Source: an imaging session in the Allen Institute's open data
# Inhibitory cells that prefer a blank screen, in a mouse that barely licked

Two in five inhibitory neurons recorded in the upper visual cortex of this mouse grew more active when an expected picture failed to appear. That looks like a signal of surprise. Yet the same cells stayed active through five minutes of empty grey screen, and most were already active on grey before the day's first picture. Pictures hold these cells down, and much of their response to a missing picture seems to be release. A second, deeper group did the reverse, staying active for as long as each picture was shown.

The mouse, meanwhile, hardly performed her task. She earned water on only 18 of 337 opportunities, and on none in the last half hour. The session therefore shows what cortical inhibition does with little recorded licking and almost no reward. It still marked changes, gaps and the identity of each picture.

## The circuit and the experiment

Inhibitory neurons in primary visual cortex fall into a few families. Parvalbumin (PV) cells quickly inhibit the cell bodies of excitatory neurons. Somatostatin (SST) cells inhibit their dendrites. VIP cells mainly inhibit SST cells, which inhibit them in return. Lamp5 and Sncg cells, including most neurons of layer 1, make up the rest.

In this adult female, the calcium indicator jGCaMP8s was expressed across inhibitory families. Two-photon imaging followed 522 cells, about 11 times a second, in eight stacked planes 400 µm wide. The planes ran from 20 µm deep, in layer 1, to 312 µm, near the bottom of layer 2/3. The recording does not reveal any cell's family, so every such assignment below is a guess.

For an hour, one of eight natural images flashed for 250 ms, every 750 ms. The image repeated for at least ten flashes and then changed, and a lick after a change earned water. On 176 occasions a flash was omitted. By protocol these images were a second set, introduced after training and already seen in an earlier session. Five minutes of grey screen came before and after the task, and a film came last. The mouse was free to run on a disc and did so about two thirds of the time.

Response sizes below are changes in fluorescence, in percent of a cell's baseline.

## 1. Inhibition has three time courses, whose mix shifts with depth

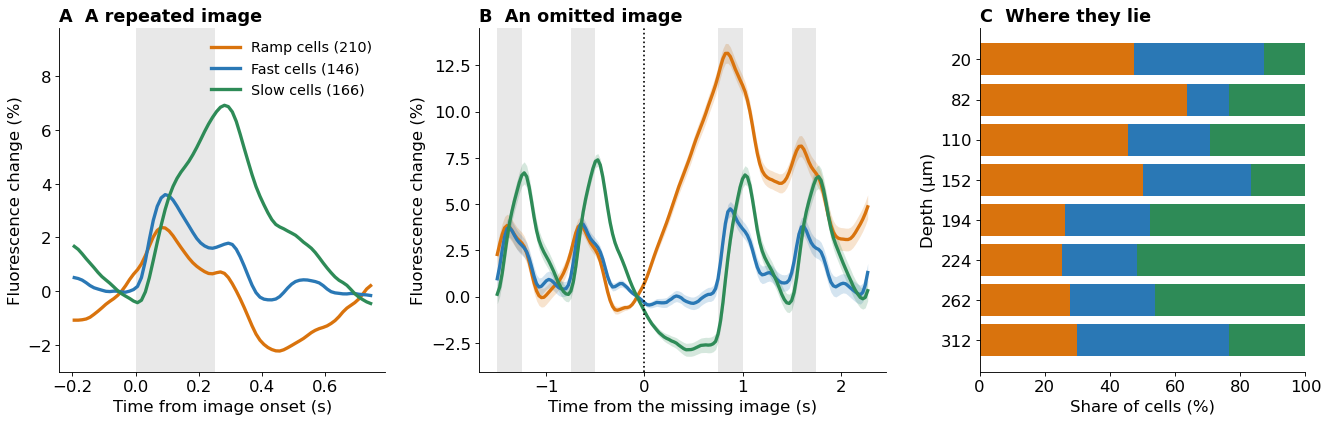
*Average activity around a repeated image (A) and an omitted one (B), and the share of each group at each depth (C). Shaded bars mark images.*

Nearly every cell (519 of 522) followed the rhythm of the flashes, but at different phases. Three groups summarise the range.

**Ramp cells** (210, or 40%) rose reliably during omissions. On an ordinary flash they peaked briefly at about 80 ms, sank to a trough at about 450 ms, and climbed again before the next image.

**Fast cells** (146, or 28%) reached half their peak about 50 ms after image onset and peaked near 90 ms. They then sagged while the image was still on. Glow from surrounding axons and dendrites peaks equally early, and may supply some 40% of this response.

**Slow cells** (166, or 32%) started almost as promptly, rising most steeply at about 70 ms, and reached half their peak at about 105 ms. They kept climbing until 280 ms, just after the image vanished. Their peak of about 7% was twice that of the fast cells.

Ramp cells made up 53% of cells from 20 to 152 µm, and 27% below that. Slow cells were concentrated between 194 and 262 µm, where they were 49% of cells, against 13% at 20 µm and 23% in the deepest plane. The groups are divisions of a continuum, although 87% of cells kept their early or late peak in independent sets of flashes.

Each image thus recruits one set of inhibitory cells briefly and another throughout, and a third set recovers in the gap. The late peak need not mean late firing, because calcium accumulates during steady firing. Excitatory synapses onto SST cells in this area are known to strengthen during a train of spikes (Nature Communications, 2023, PMC10630508). That would help sustain a response, so the slow group is plausibly rich in SST cells. The deeper fast cells may be PV cells, but those in layer 1, where PV cells are essentially absent, must be something else.

## 2. Cells that signal an omission also prefer a blank screen

When a flash was omitted, ramp cells rose by 9.4% on average and kept rising until the next image arrived. The group rose on 92% of omissions, and each cell's ramp size was highly repeatable between alternate omissions (correlation 0.95). The ramp was similar whether the mouse ran throughout (9.2%) or stood still (8.0%). It was smallest in the first ten minutes (6.5%) and held at 9–11% thereafter, long after rewards had ended.

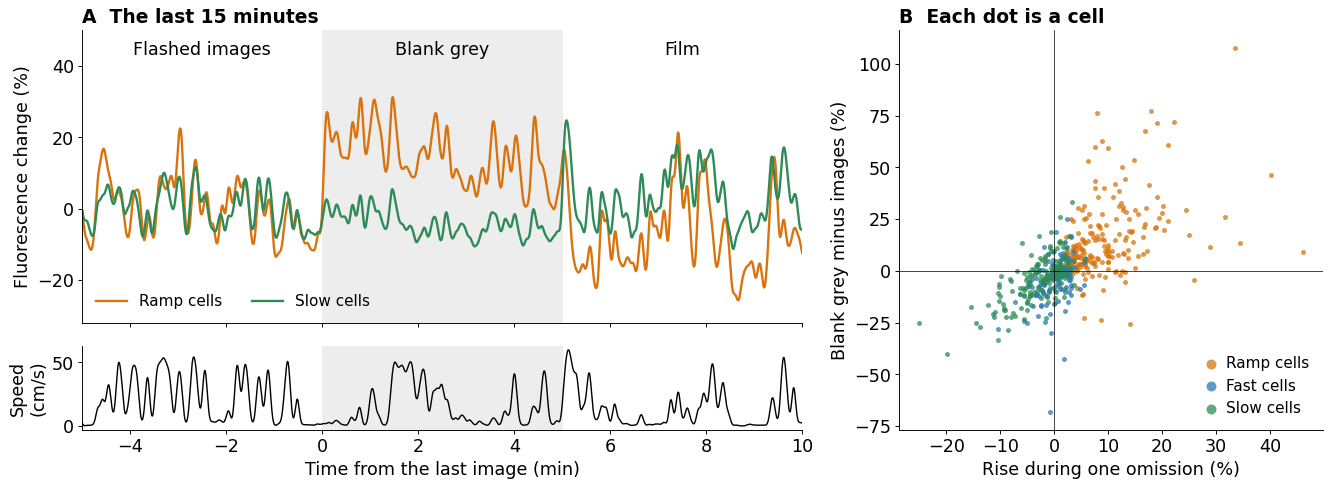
*A: ramp and slow cells as the task gives way to grey screen and then a film, with running speed below. B: each cell's omission response against its preference for prolonged grey.*

The long grey periods show what this ramp is heading towards. After the task, ramp cells settled 15% above their level during images, comparing running with running and rest with rest. Of these cells, 88% were more active on grey. The group was still 12% higher in the final two minutes, when any expectation of a flash should have lapsed. Fast and slow cells were about 4% lower. Across all cells, the response to a single omission predicted the preference for prolonged grey, with a rank correlation of 0.70.

The same relation held for the grey period before the task (0.64), when no flash rhythm had yet been shown that day. Because it appears in both orders, slow drift in the recording cannot explain it. The film, which offers continuous pattern with no gaps, pushed ramp cells 21% below their grey level and lifted slow cells by 8%.

Other work shows that VIP cells ramp between familiar images and during omissions, whereas novel images drive them directly (Garrett and colleagues, eLife, 2020). The ramps here resemble the familiar pattern. High-contrast patterns are also known to suppress VIP cells and excite SST cells (Millman and colleagues, eLife, 2020). A plausible guess is that images recruit the slow cells, the slow cells inhibit the ramp cells, and grey lets the ramp cells recover. The recording gives no direct sign of that inhibition, since pairs of ramp and slow cells fluctuated weakly together from flash to flash (mean correlation about 0.1).

Ramping is probably not confined to VIP cells, since 26 of the 55 cells in the 20 µm plane did it. Sncg cells and some Lamp5 cells are also known to be suppressed by visual patterns (Bugeon and colleagues, Nature, 2022).

The ramp began about 0.3 s before the image was due and steepened smoothly, with no clear break at the due time. Before ordinary flashes it had already reached about 10% per second, and in omissions it settled at 15% per second. Spike recordings in this task likewise show ramps running uninterrupted through omissions (Science Advances, 2025, PMC12094227). Because the rhythm never varied, recovery from the last image cannot be separated from anticipation of the next.

## 3. A new image doubles the response, with or without a lick

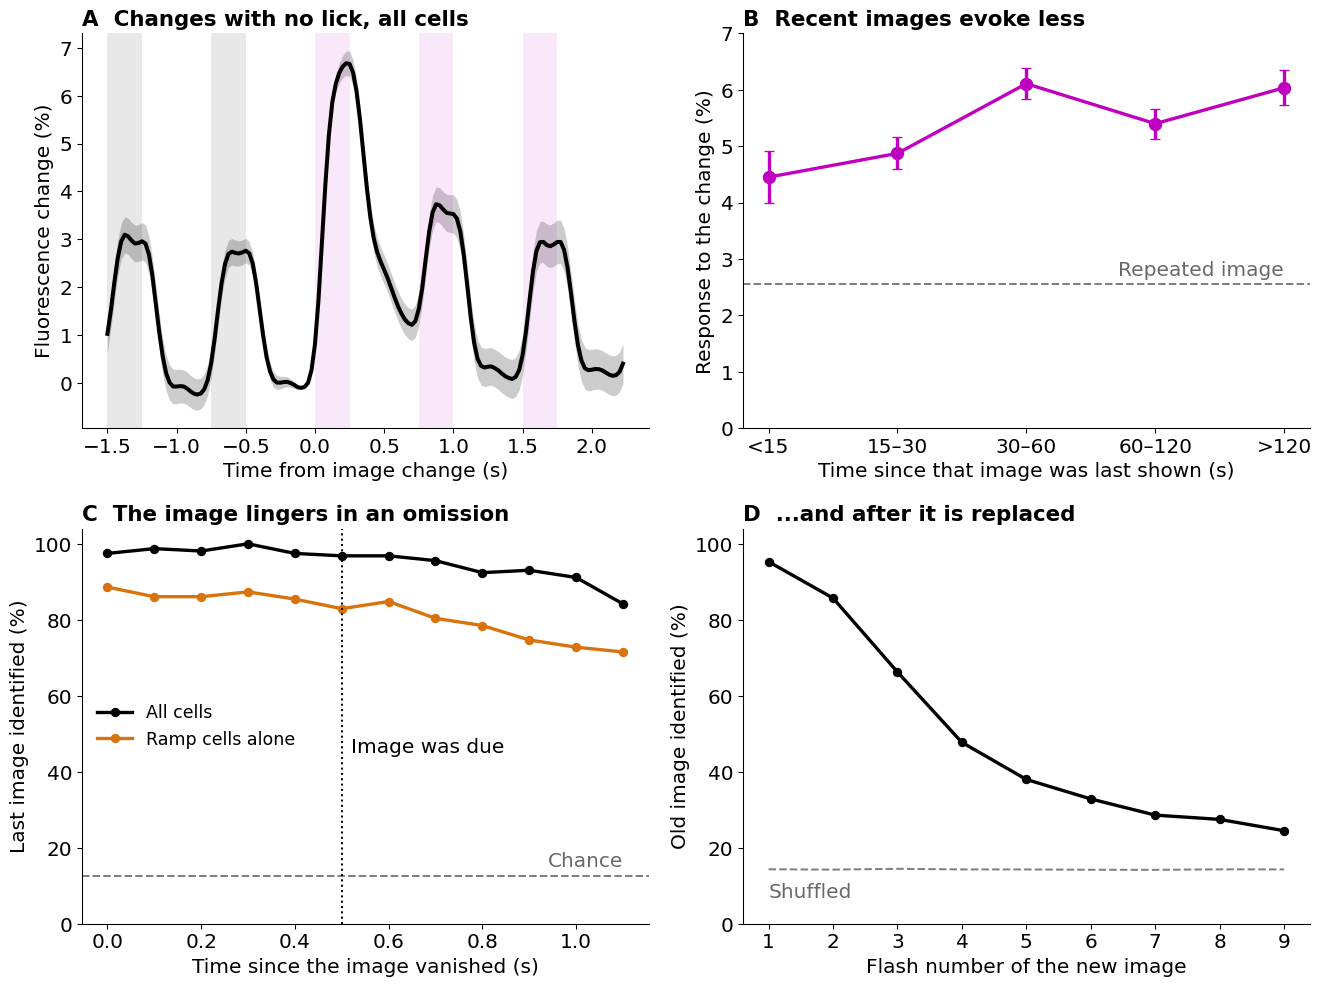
*A: the population response as the image changes from one (grey bars) to another (pink bars). B: that response against the time since the new image was last seen. C and D: how often the population's fluorescence identifies an image that is no longer on the screen. In D the choice is among the seven images not being shown.*

Across 289 changes with no lick, the average cell responded by 5.6%, against 2.6% for the preceding repeat. The increase was reliable in 236 cells (146 after a stricter allowance for surrounding glow), and only one cell reliably did the opposite. All groups took part: the response grew 3.1-fold in ramp cells, 2.5-fold in fast cells and 1.8-fold in slow cells. Even cells that prefer grey were briefly excited by a new picture. The extra response was gone by the second flash.

This signal owed little to behaviour. The 18 rewarded changes evoked 6.1%, and unlicked changes from the same half of the session evoked 5.9%. A change added 3.3% when the mouse had been running and 3.6% when she had been still. Population activity distinguished a single change from a repeat 85% of the time on held-out trials, and still did so 82% of the time in the last fifth of the task.

Recently seen images evoked somewhat less. An image returning within 15 s evoked 4.4%, whereas one absent for over 30 s evoked 5.8%, after allowing for image identity and running. This effect was weak (correlation about 0.15 with log time, p about 0.01) and reliable only in the first half of the task. The number of times the outgoing image had repeated, from 10 to 50, made no difference. The extra pause of an omission raised the next response only from 2.9% to 3.6%.

The probable mechanism is adaptation of the excitatory inputs that carry each image. They would weaken after one flash and perhaps take tens of seconds to recover fully, while a different image arrives through rested inputs. A violated prediction remains possible, because ten repeats may already be enough to establish an expectation fully.

## 4. An image leaves a calcium trace for seconds

During a repeated flash, the pattern of fluorescence across cells identified which of the eight images was showing more than 99% of the time on held-out trials. The pattern outlasted the image. At the end of an omission, 1.1 s after the screen went grey, it still identified the last image about 85% of the time, where chance is 12.5%. Ramp cells alone reached 72%. Running speed carried almost no such information (14%).

The trace even survived replacement. Among the seven images not being shown, the old one could be picked out on 95% of first flashes of the new one, 66% of third flashes and 38% of fifth flashes, against 14% for shuffled labels. On the first flash, the old pattern was about twice as strong as the new one, which took the lead on the second.

The cells' responses, however, switched at once. The rise evoked by that first flash identified the new image 82% of the time and did not favour the old one. What lingered was the standing level of fluorescence beneath each response. Likewise, the omission ramp itself barely identified the last image (19%). That is close to the report that VIP omission responses carry no information about the preceding image (Najafi and colleagues, iScience, 2025).

The trace is therefore probably leftover calcium. It outlasted the decay of the slow cells' average flash response, which had a time constant of about 0.4 s. But the new pattern built up about as gradually as the old one faded, just as a slow component of calcium clearance would predict. Whether any of it is passed on in spikes is unknown.

## 5. Image preferences are broad and hold for the hour

In all, 322 cells (62%) responded differently to different images. They included 80% of slow cells, 60% of fast cells and 49% of ramp cells. Preferences were graded: on held-out trials, selective slow cells gave 7.7% to their best image and still 2.2% to their worst. Three of the eight images were the favourites of two thirds of the selective cells.

These preferences lasted the hour. The median selective cell's profile across images correlated at 0.80 between the first and second halves, against 0.81 between randomly interleaved halves. Only 54% of cells kept the same favourite, but the figure was 51% for interleaved halves. Apparent switches therefore reflect noise among near-equal images. This held even though the mouse went from continuous running to intermittent bouts and stopped earning water.

Broad, stable tuning is what would be expected if each inhibitory cell pools a fixed set of excitatory neighbours with varied preferences.

## 6. Running lifts most cells and prolongs the slow cells' climb

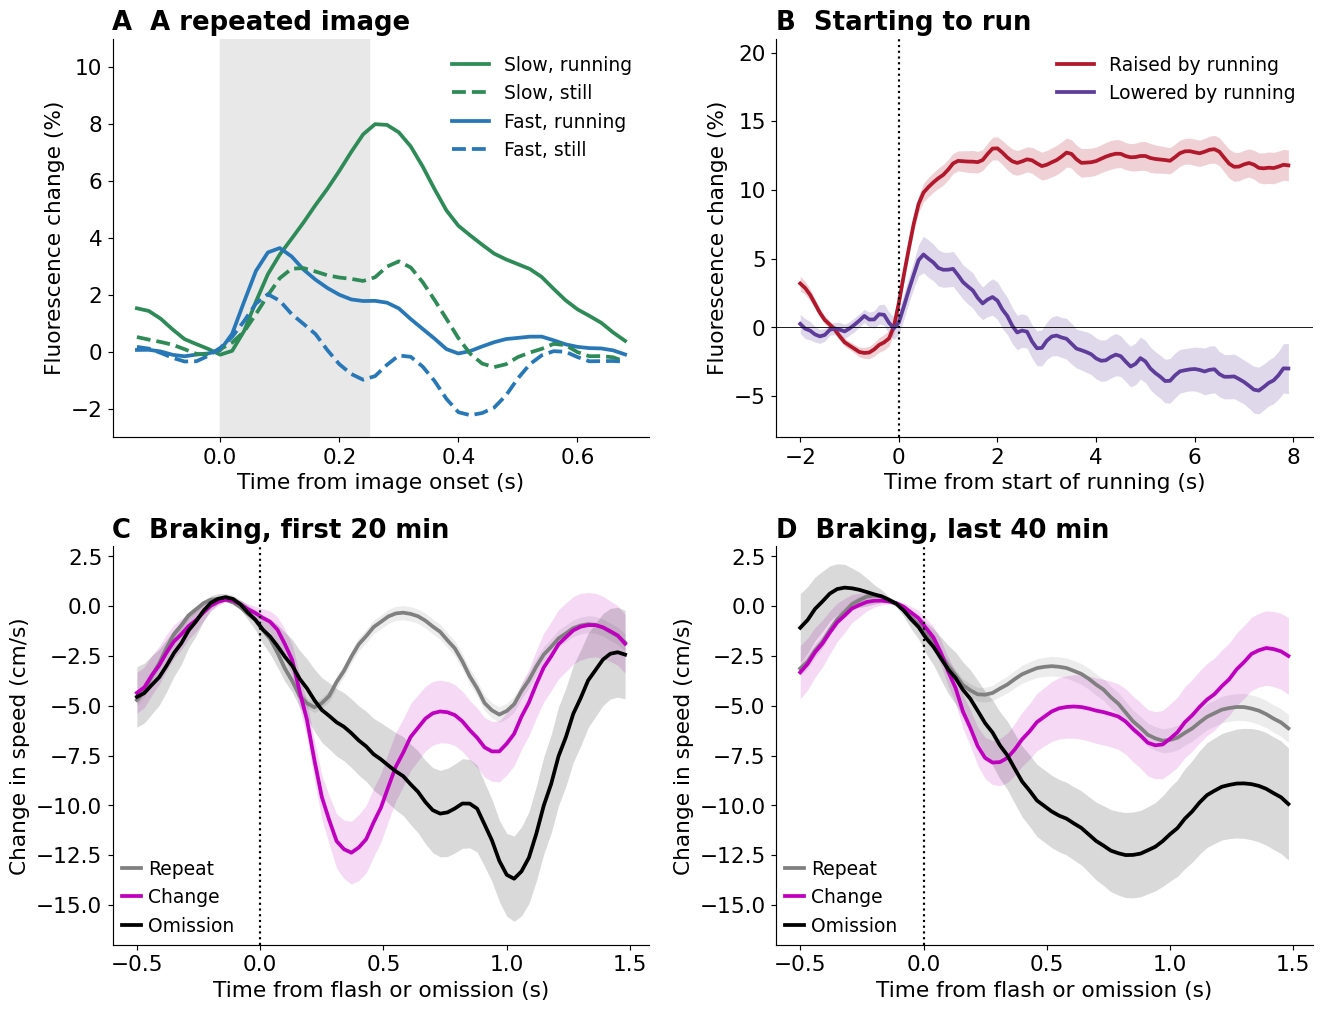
*A: responses to a repeated image during running and rest, measured from image onset. B: activity at 66 starts of running. C and D: how the running mouse slowed when no lick was recorded.*

Running raised activity in 422 cells (81%), by a median of 15%. That is several times the average response to a repeated image. These cells reached half their rise within about 0.35 s of the start of a run. Each cell had its own sensitivity, which was stable between earlier and later stretches of the task (correlation 0.88).

Running also enlarged the average response to a repeated image, from 1.0% to 2.5%. The fast cells' early peak grew from about 2% to 3.5%. In slow cells the first 100 ms grew by about a third, but the main effect came later. At rest they levelled off near 3% after 120 ms, whereas during running they climbed on to about 8%. Their long climb thus belongs to the running state. Across the population, the rise evoked by a single flash identified the image 75% of the time during running and 51% at rest.

Ramp cells and slow cells, which images push in opposite directions, both rose with running. If they are VIP and SST cells, this argues against a simple scheme in which running excites the first and thereby silences the second. It agrees with findings that VIP, SST and PV cells all increase with locomotion during visual stimulation (Pakan and colleagues, eLife, 2016). A reasonable guess is that running both amplifies the arriving visual input and sustains the recurrent excitation that follows.

Only 17 cells were convincingly less active during running, and 15 of them lay within 110 µm of the surface. That bias is uncertain, because stronger surrounding glow at depth left nine other candidates in doubt. The 17 rose slightly when a run began and sank only after a few seconds. They may follow a slower state, such as prolonged calm. Some neurogliaform cells, a Lamp5 type, are known to prefer quiet states (Bugeon and colleagues, 2022). Pupil size was not available, so running and arousal cannot be separated here.

## 7. The mouse noticed more than her licks show

The mouse began licking after 5% of changes and under 1% of repeats. Her running gave a fuller account. Her speed dipped with the ordinary flashes, and more deeply at a change. In the first 20 minutes, she braked to less than a quarter of her speed after 28% of changes with no recorded lick, against 10% of repeats. Later she stopped often anyway, and near-stops no longer told the two apart (26% against 23%). Yet a change still slowed her by 7 cm/s within half a second, against 4 cm/s for a repeat. This extra braking outlasted the rewards, though it was no longer reliable in the final 20 minutes. Omissions brought near-stops both early and late, on 36% of occasions overall against 17% for repeats.

Some apparent misses were therefore seen. She may have been uninterested in the water, or the sensor may have missed licks, since no reward was followed by more than two recorded licks within four seconds.

The size of the inhibitory response to a change did not predict how hard she braked. Nor can braking explain the omission ramp, because slowing down lowers the ramp cells' activity, and they rose regardless.

## What this session suggests

In this one mouse, the screen determined which inhibitory cells were active, and running determined how strongly. Blank grey favoured a mostly superficial group, pattern favoured a deeper and more sustained one, and a new image briefly recruited both. These responses continued when rewards had ceased, so a strong signal of change in this cortex need not lead to a recorded lick. The main open question is whether the ramp and slow cells are in fact the mutually inhibiting VIP and SST families, and which layer 1 cells ramp along with them.

